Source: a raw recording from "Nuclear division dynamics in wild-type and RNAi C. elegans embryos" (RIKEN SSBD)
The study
The collection consists of 3D time-lapse DIC recordings of early C. elegans embryos, either wild type (N2) or with one gene silenced by RNAi, made to measure nuclear division dynamics.

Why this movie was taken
It is one of several recordings of embryos after RNAi of rpb-8 (F26F4.11), a gene encoding an RNA polymerase subunit; wild-type recordings in the same set allow comparison. Nobody selected it for what it shows, so it may be uneventful. Imaging is label-free DIC: no fluorescent marker, and contrast comes from optical differences within the embryo. The six panels are six focal planes of the same embryo, 3.5 µm apart, in reading order, so a nucleus can pass from one panel to the next. Scale 0.158 µm per pixel. There are 179 frames, 40 s apart, from 0 to 118.7 min; time since fertilisation is not recorded, so 0 is only the start of filming. Anterior is not marked. Each frame was shrunk and divided by its median brightness, so overall brightness changes over time are not meaningful. 16 frames are missing and appear black. RNAi was done before filming; no treatment occurs during it.

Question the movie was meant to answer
When and where do nuclei and cells divide in this rpb-8 RNAi embryo, and does their timing or arrangement differ from wild type?

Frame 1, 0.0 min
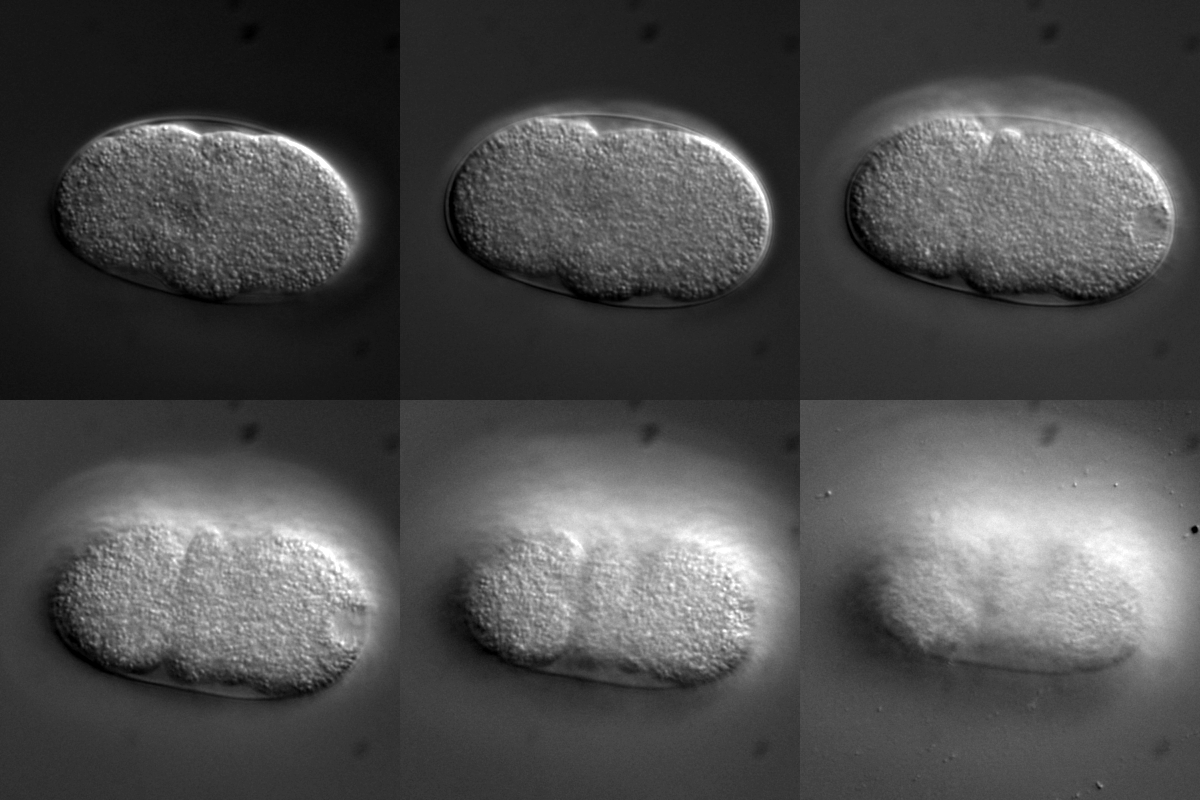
This is a single *C. elegans* zygote inside its eggshell, most likely before first mitosis. In wild type, the sperm's centrosomes mark the future posterior, and actomyosin flows toward the anterior, helping to segregate PAR proteins. The pronuclei then meet, and an off-centre spindle divides the zygote into a larger AB and a smaller P1. Early divisions run largely on maternal RNA and protein, with zygotic transcription beginning around the four-cell stage. RPB-8 is a subunit shared by RNA polymerases I, II and III. Its depletion might therefore spare the first cleavages and alter later timing, such as that of the gut precursors, unless oogenesis was also affected.

The cortex is contracting now: notches indent both flanks, and a fold crosses the surface in the lower-row planes, while yolk-granule-filled cytoplasm stays continuous across the upper-left planes. That fits ruffling and a pseudocleavage furrow, which normally relaxes, rather than a completed division. A smooth, granule-free area against one pole is probably the sperm pronucleus, which would make that end posterior. I cannot identify the oocyte pronucleus, and no spindle is evident. Actomyosin contractility therefore appears active despite the RNAi; nothing yet tests division timing.

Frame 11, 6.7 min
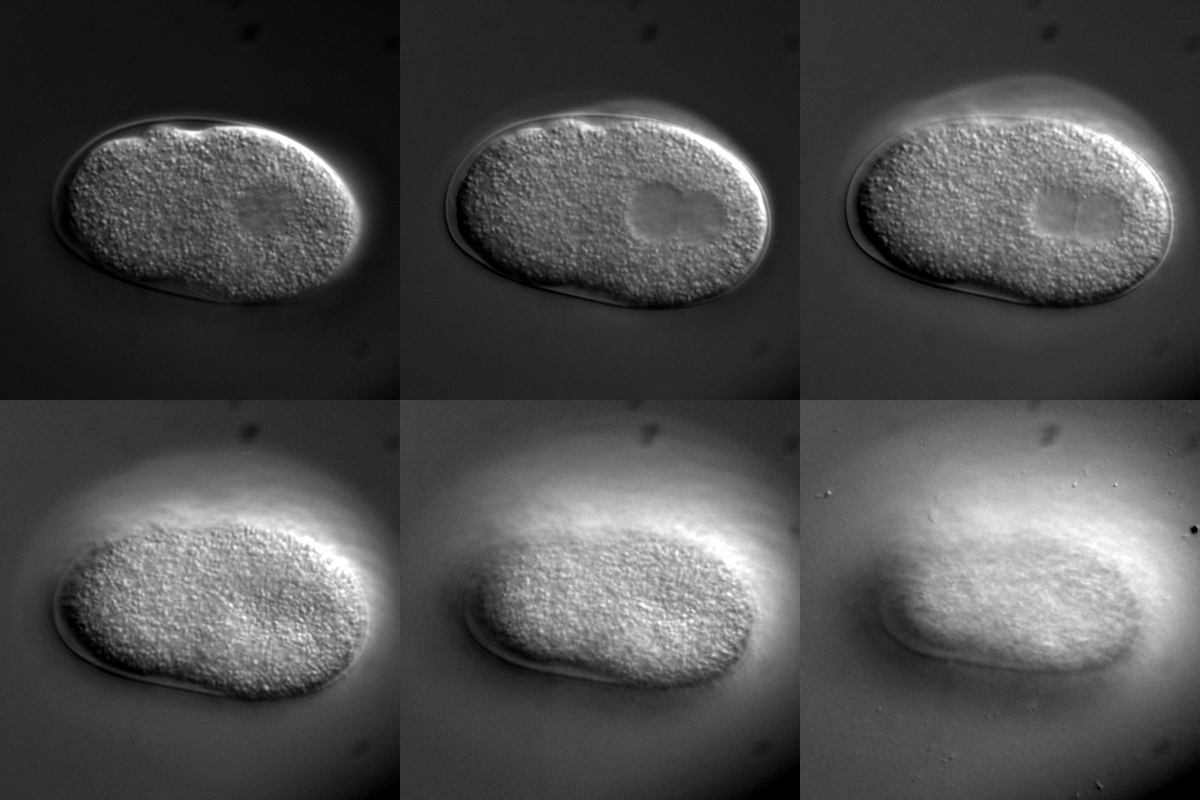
The zygote has completed pronuclear migration and its pseudocleavage furrow has relaxed. The furrow deepened by 1.3 min, nearly pinching the cell in some planes, and was still deep at 6.0 min. By 6.7 min it is reduced to shallow dents, confirming that it was not cytokinesis.

The oocyte pronucleus can now be identified: a smooth patch anterior to the furrow at 1.3 min reached the furrow by 3.3 min, was passing through it at 4.0 min and lay beyond it, beside the sperm pronucleus, at 4.7 min. Most of its visible travel was therefore fast and late, as expected for dynein-driven transport along sperm-aster microtubules. The sperm pronucleus enlarged at its pole, then moved inward. This meeting near that pole supports calling it posterior.

By 6.0 min the two press flat together, separated by a thin line that is probably their apposed envelopes, so they have met but not mixed. Centrosomes probably sit near the junction, though DIC does not resolve them here. Sperm asters and cortical contractility thus appear functional after rpb-8 RNAi; meeting between 4.7 and 6.0 min gives a timing landmark for wild-type comparison.

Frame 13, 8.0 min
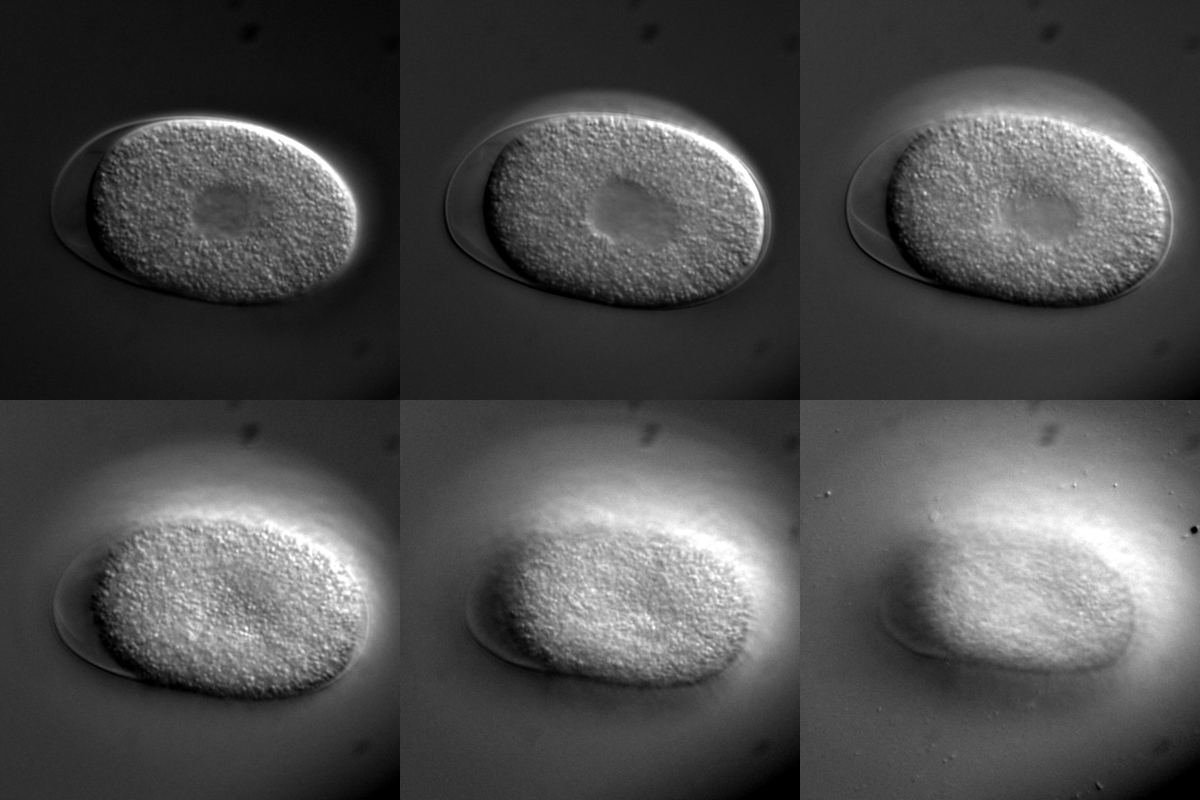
The joined pronuclei are being centred as the zygote's cortex relaxes. Their centre lay roughly 70% of the way from the anterior to the posterior end of the cell at 6.7 min, about 60% at 7.3 min and just past mid-length by 8.0 min. In wild type, this movement is driven mainly by dynein pulling on astral microtubules, and the centrosome pair rotates to align the future spindle along the long axis. The complex now extends obliquely through the upper three planes and its flat junction is less distinct, so it has probably turned, although DIC does not show the centrosomes. No spindle is visible.

The last furrow dents vanished by 7.3 min, and the cell shortened while its flanks filled out against the eggshell, leaving a widening gap at the anterior pole. This looks like rounding at nearly constant volume, probably as pseudocleavage contractility gave way to more even cortical tension. Centration therefore works after rpb-8 RNAi, and mitosis has not visibly begun.

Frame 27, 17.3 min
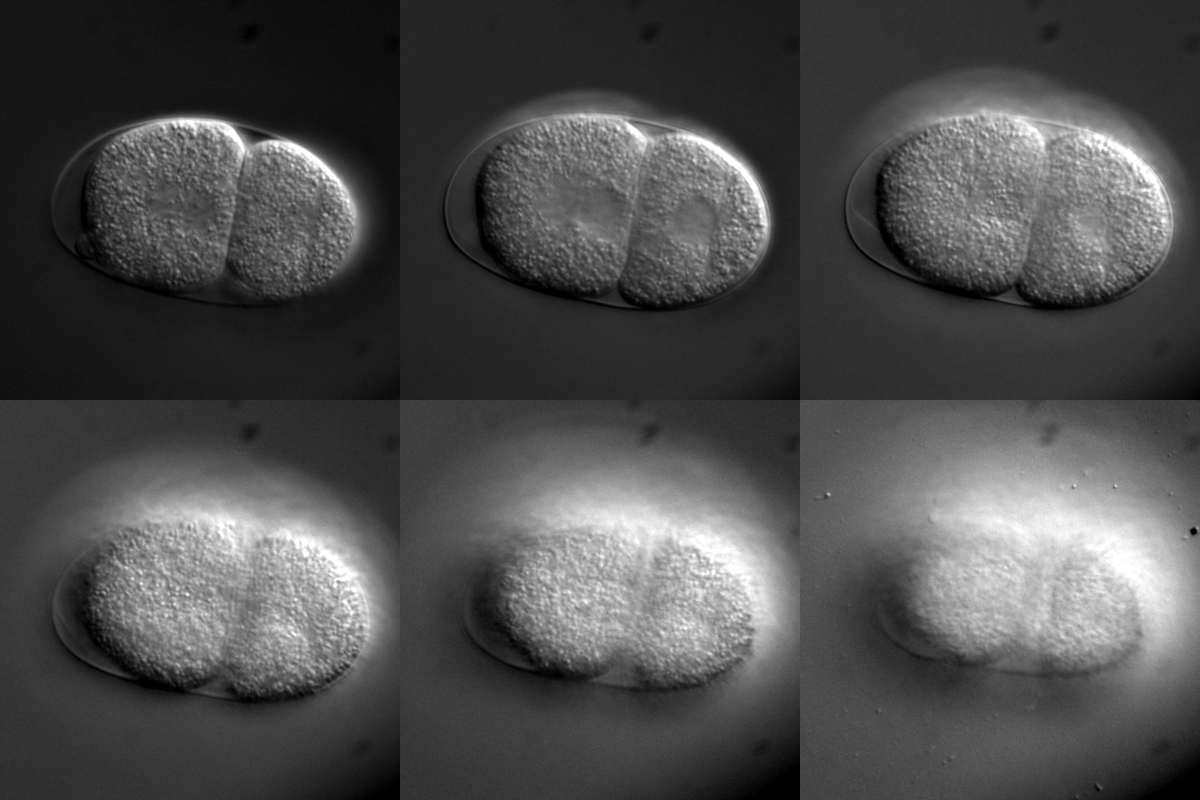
The zygote has completed its first mitosis and divided asymmetrically into AB and P1. By 10.7–11.3 min the rounded pronuclear complex had given way to a granule-free spindle region along the long axis, so the envelopes had probably broken down. By 12.7 min this region was longer and lay closer to the posterior pole, consistent with anaphase. In wild type, stronger posterior pulling by cortical dynein, under GPR-1/2 and LIN-5, shifts the spindle this way.

Cytokinesis had begun by 13.3 min, with both flanks furrowing and one deeper, and a continuous boundary crossed the cell by 15.3 min. AB takes slightly more than half the length, supporting the posterior assignment. At 16.0 min, P1's flattened transverse clear zone was probably its broad posterior centrosome. A smooth oval nucleus now stands out in P1; AB's clear area, near the new boundary, is less sharply outlined.

Furrowing about 7–9 min after pronuclear meeting is broadly wild-type-like, so rpb-8 RNAi has not obviously disrupted this maternally supplied division.

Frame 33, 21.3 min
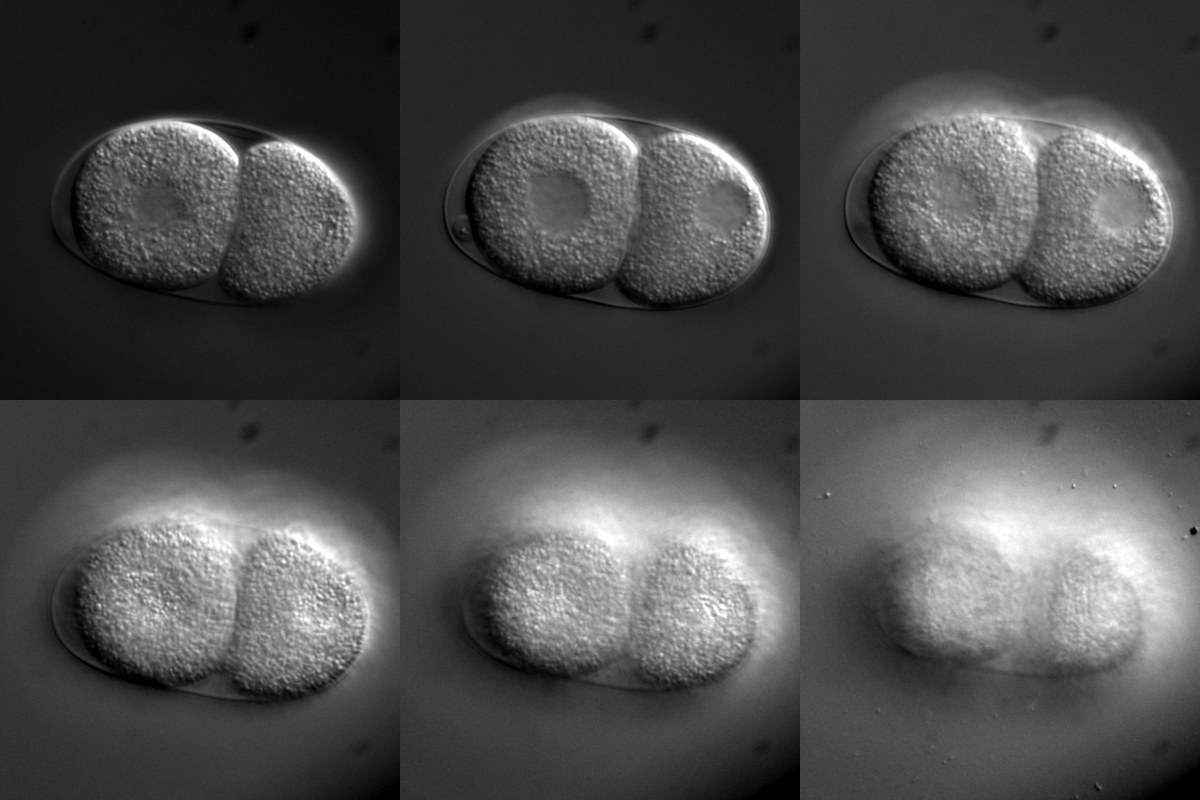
AB and P1 are in interphase, rebuilding and repositioning their nuclei after mitosis. AB's nucleus first lay at the boundary-facing end of a granule-poor zone. It then moved anteriorly and became larger, rounder and more sharply outlined, reaching near mid-cell by 21.3 min. P1's nucleus moved the opposite way, from mid-cell close to the posterior pole by about 19.3 min, and also went deeper into the stack. Each nucleus thus moved toward the side its inherited centrosome should occupy, probably drawn by dynein on astral microtubules. Growth fits nuclear import and chromatin decondensation, so these functions seem intact after rpb-8 RNAi.

AB has also rounded up, narrowing the anterior gap, and its boundary now bulges into P1, suggesting higher pressure in AB. A small round body in that gap is probably a polar body, which supports the anterior assignment. Both nuclei remain intact, so second-division timing and P1's centrosome rotation are still untested.

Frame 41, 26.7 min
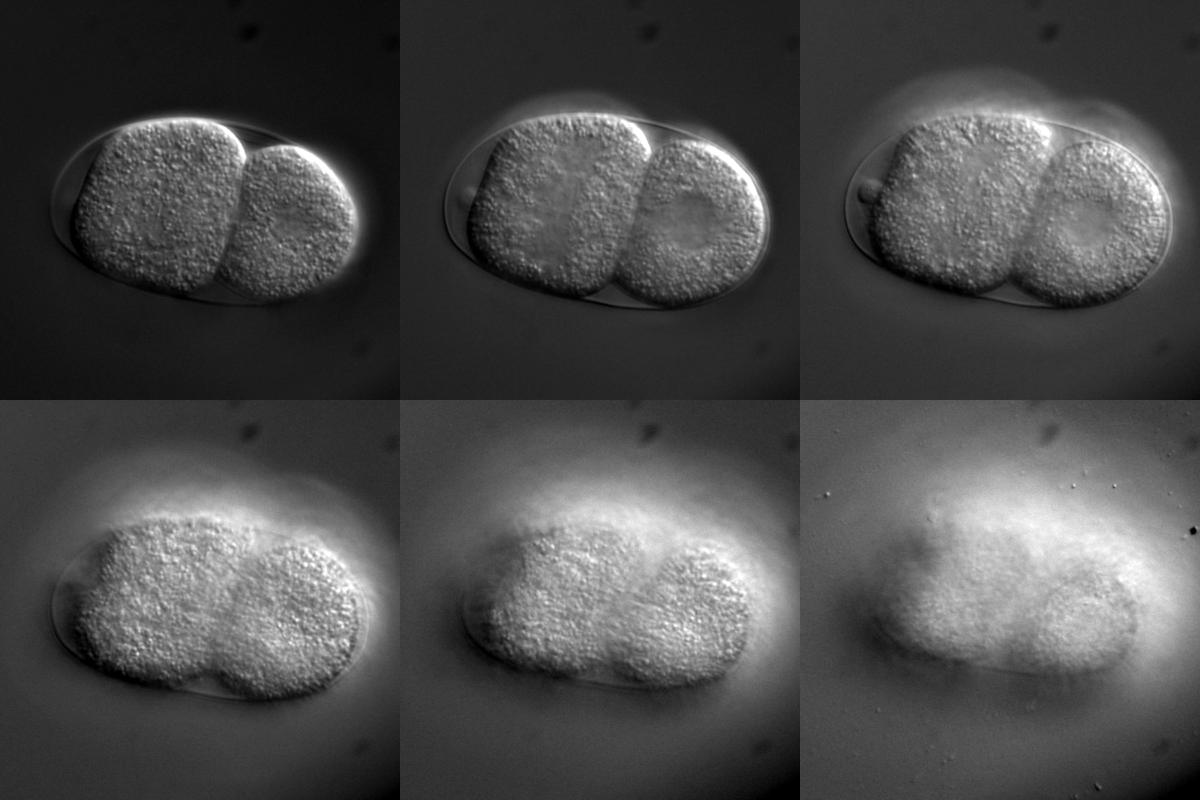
AB has entered mitosis ahead of P1. Its nucleus lost its sharp outline between 24.7 and 26.0 min, consistent with envelope breakdown. By 26.7 min a diffuse granule-poor zone stretches across the cell, and AB has abruptly become squarer, with a flatter, tilted boundary with P1. Spindle elongation across the embryo's long axis, probably early anaphase, would explain this shape change; no furrow is visible yet.

P1's nucleus moved from near the posterior pole to mid-cell by about 24.0 min, while P1 rounded up. In wild type, this centration accompanies rotation of the centrosome pair onto the long axis by dynein. P1's clear zone now looks longer along that axis and its edge softer, so rotation and late prophase are likely but not proven.

AB's lead matches wild type, where it partly reflects higher PLK-1 in AB and a stronger replication checkpoint in P1. This asymmetry in timing therefore seems to survive rpb-8 RNAi.

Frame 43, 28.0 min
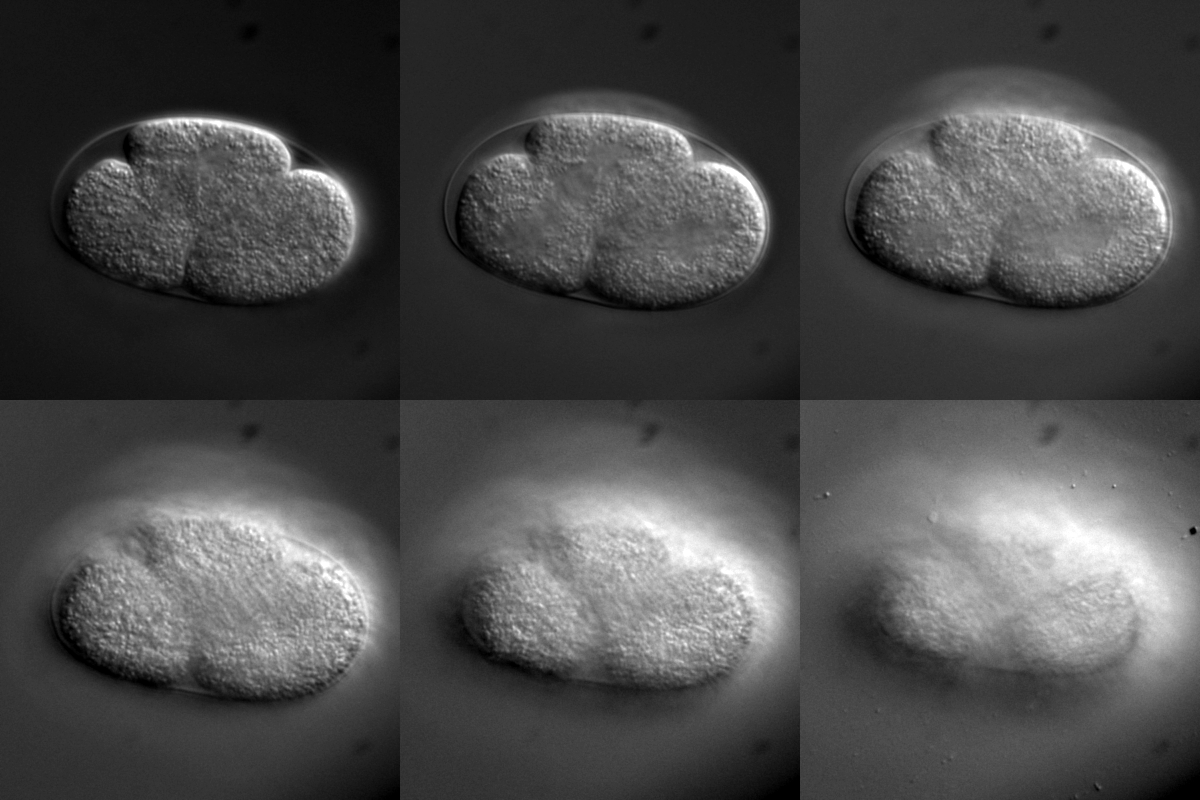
AB is now in cytokinesis, and its daughters are skewing into the arrangement expected of a four-cell embryo. A notch cut into AB's anterior-dorsal flank by 27.3 min and was deeper by 28.0 min, separating an anterior lobe, the future ABa, from a dorsal lobe, the future ABp. The dorsal lobe has slid over P1, while P1 extends forward beneath it. In wild type, the eggshell blocks elongation across the short axis, so the lengthening AB spindle tilts and one daughter is pushed posteriorly. That side becomes dorsal, here opposite the ABa–P1 contact. I cannot confirm complete separation of the daughters.

P1 has entered mitosis too: its oval nucleus blurred by 27.3 min and is now a clear streak along the embryo's long axis, so its envelope has probably broken down around a spindle. This strengthens the case for centrosome rotation. P1 trails AB by roughly 2 min, close to wild type, so rpb-8 RNAi has not visibly altered timing or orientation here.

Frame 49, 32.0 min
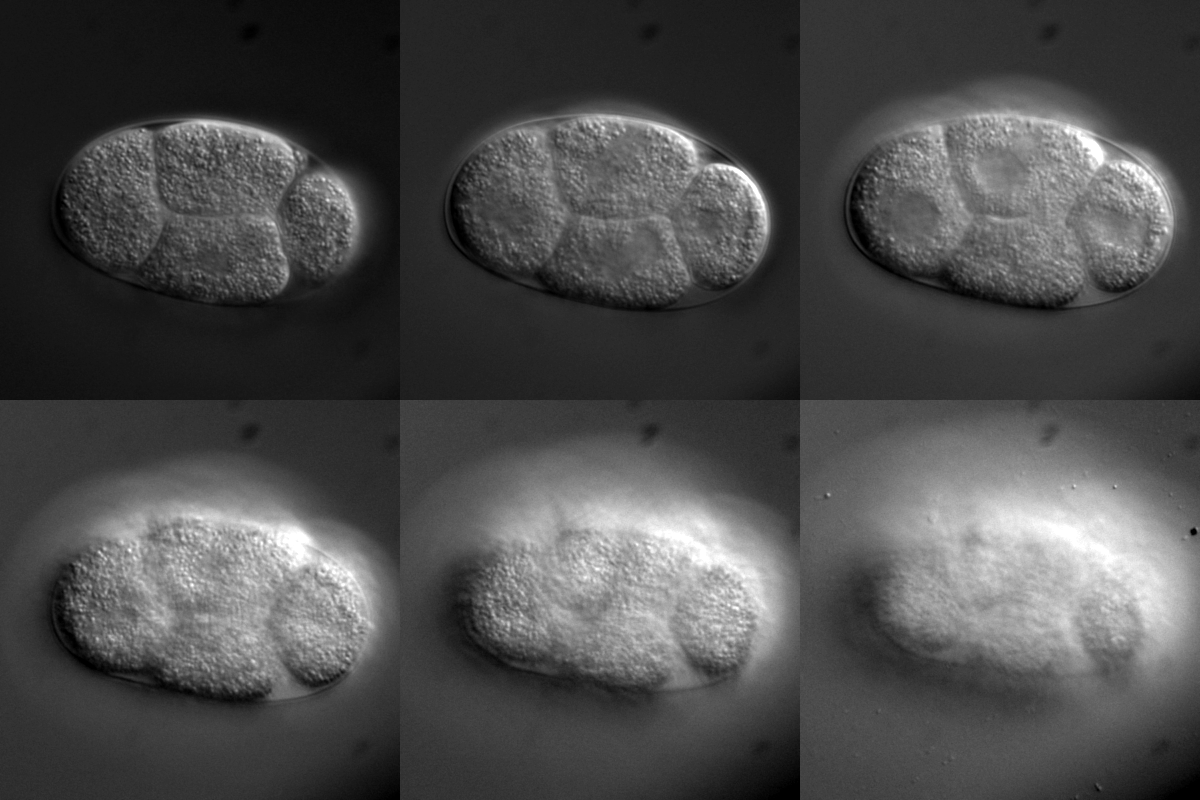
The embryo has reached the four-cell stage. The boundary between ABa and ABp is now continuous, confirming that AB finished cytokinesis. P1 stretched along the long axis and began separating in deeper planes by 29.3 min; by 30.0 min it had formed a larger ventral EMS and a smaller posterior P2. This lengthwise, unequal division confirms P1's spindle orientation, and its roughly 2 min furrowing lag behind AB preserves the earlier mitotic delay.

The cells then pressed together into a diamond, ABp flattening against EMS and also meeting P2, while EMS separates ABa from P2. In wild type, these contacts let P2 signal to ABp through APX-1/GLP-1 Notch and to EMS through MOM-2/Wnt. Round, granule-free nuclei re-formed in ABa, ABp and P2 by 31.3–32.0 min; EMS's is fainter and lies in shallower planes.

Arrangement still looks wild type. Zygotic transcription normally begins in somatic cells about now, with PIE-1 repressing it in P2, so later cycles should better test RPB-8 loss.

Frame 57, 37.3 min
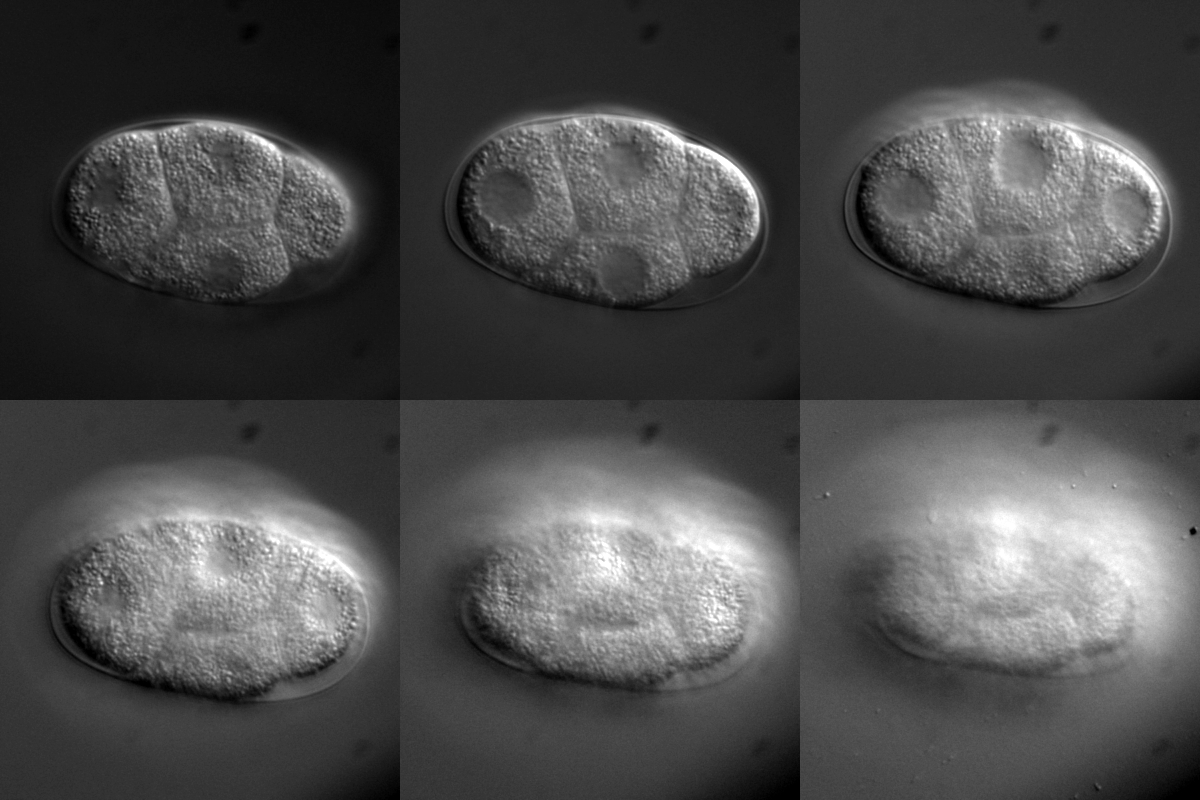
All four cells are in interphase, enlarging their nuclei while they pack more tightly together. The nuclei of ABa, ABp and EMS become larger, smoother and better outlined, consistent with continued import and chromatin decondensation after rpb-8 RNAi. No envelope has broken down, about 10 min after AB furrowed; wild-type AB daughters also normally remain undivided at this point.

P2 bulged as a separate sphere until about 34.7 min and was flattening by 35.3 min. By 36.7 min it had flattened against ABp and EMS, nearly closing the dorsal notch, while space opened between the cells and the eggshell at the anterior pole and along the posterior-ventral side. This relatively abrupt compaction probably reflects higher tension on free surfaces than at cell contacts, with cadherin HMR-1 supporting adhesion. Broader contacts could also aid P2 signalling, which DIC cannot show.

The EMS nucleus now lies near the ventral surface and in shallower planes, but other nuclei also appear shallower, so some of this may be embryo rolling or focus drift.

